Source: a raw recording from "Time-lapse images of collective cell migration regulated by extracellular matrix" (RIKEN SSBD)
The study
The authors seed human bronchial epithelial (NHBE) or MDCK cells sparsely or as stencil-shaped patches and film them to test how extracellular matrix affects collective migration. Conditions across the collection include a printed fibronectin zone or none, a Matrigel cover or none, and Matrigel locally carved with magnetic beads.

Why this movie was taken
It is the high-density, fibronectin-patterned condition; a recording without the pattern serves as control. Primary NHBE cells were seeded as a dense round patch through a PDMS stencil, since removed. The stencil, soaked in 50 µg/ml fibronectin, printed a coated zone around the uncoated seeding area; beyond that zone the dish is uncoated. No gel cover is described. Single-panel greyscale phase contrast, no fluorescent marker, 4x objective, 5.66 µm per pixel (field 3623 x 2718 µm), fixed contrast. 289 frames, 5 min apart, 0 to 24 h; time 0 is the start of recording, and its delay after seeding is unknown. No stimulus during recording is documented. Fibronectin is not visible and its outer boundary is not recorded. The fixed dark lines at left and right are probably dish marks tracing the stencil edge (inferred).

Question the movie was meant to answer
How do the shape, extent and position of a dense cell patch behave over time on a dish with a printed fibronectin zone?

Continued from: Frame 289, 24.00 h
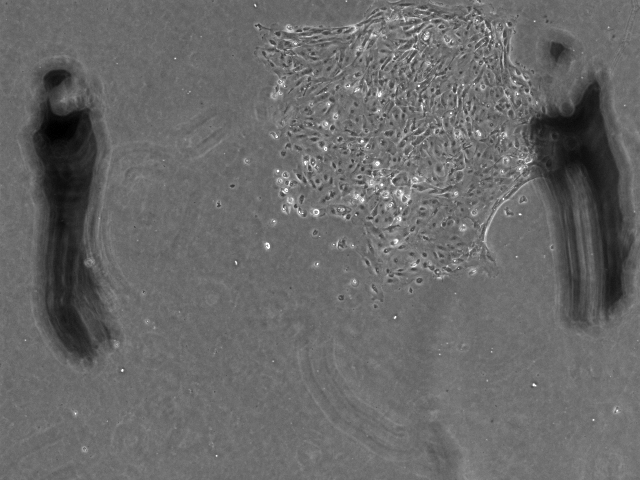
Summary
Bronchial epithelial cells grip the dish, pull on one another through their contacts and move as a mechanically linked sheet. Its shape depends on edge traction, internal contraction and cohesion. At 0 h the patch was a crowded disc about 1.1 mm wide. Until about 4 h it mostly expanded, while short-lived leaders with visible lamellipodia appeared and interior cells flattened. Between about 4 and 5 h the interior turned into a common flow up and to the right, and the lower-left rear let go, leaving cells behind. At 5-7 h the whole layer moved at about 45 µm/h. From about 6 to 10 h the rear ran slightly ahead of the front, so the sheet shortened a little (area down about 6%). Between about 7 and 14 h the lower-right tip repeatedly gripped and slipped. The rear then slowed to the front's pace by about 10-12 h, and the sheet grew again. From 17.8 h several fronts stretched it outward, the lower lobe held, and a deep, smooth arch formed at the lower right. By 23.8 h even the left rear had regained ground. The cells ended flatter, often elongated and more widely spaced. Integrin traction and actomyosin contraction are probable drivers, neither directly visible.

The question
The patch stayed largely cohesive but did not keep its shape, size or position. Its area rose from about 0.96 to at least 2.0 mm², and its centre moved about 0.4-0.45 mm up and to the right, relative to fixed dish marks. The round outline at 0 h had expanded by 3.42 h, had a withdrawn lower-left border by 5.92 h, advanced toward the upper right at 14.83 h, and was a large irregular sheet at 24.00 h. The upper limit is hidden by the field edge at the end, and the right margin lies on a dish mark. The movie answers the descriptive question clearly until late, but cannot show what fibronectin did. The unpatterned control patch behaved much alike: it drifted about 0.3 mm in its first 10 h at similar speed, stranded cells behind it, and more than doubled its area by 24 h. It differed in that its drift then stopped, whereas this patch kept drifting, more slowly, to the end. With one patch of each and no visible coating boundary, that difference may be chance.

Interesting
1. Group drift began at about 4-5 h, while the patch was still growing and as its rear let go. The front did not accelerate afterwards; shortening ended because the rear slowed, from about 50 to 25 µm/h between 6 and 12 h. Since the control also broke symmetry, drift is probably intrinsic to a contractile, crowded patch, and fibronectin might prolong it. The order is fairly certain here, the mechanism not. Replicates with labelled fibronectin, traction force microscopy and mild myosin inhibition would test it, including whether an uneven coating sets direction.

2. The lower-right arch stayed smooth while its ends advanced, and kept its curve when a neighbouring spike withdrew at 24 h. A supracellular actomyosin cable held by other adhesions could explain this, as purse-string contraction is favoured at concave edges in other epithelia (PMC12527913); moderate confidence. Laser-cutting the rim should cause recoil, and actin and myosin labels should show a cable.

3. Cells left outside often stayed put, yet some crawled alone, one almost 200 µm in three hours. The left border later advanced again, as did the control's former rear. Stranded cells may differ in adhesion or junctions, and deposited matrix may help reoccupation; the second idea is speculative. Single-cell tracking, E-cadherin and integrin staining, and matrix staining along the vacated path would test both.

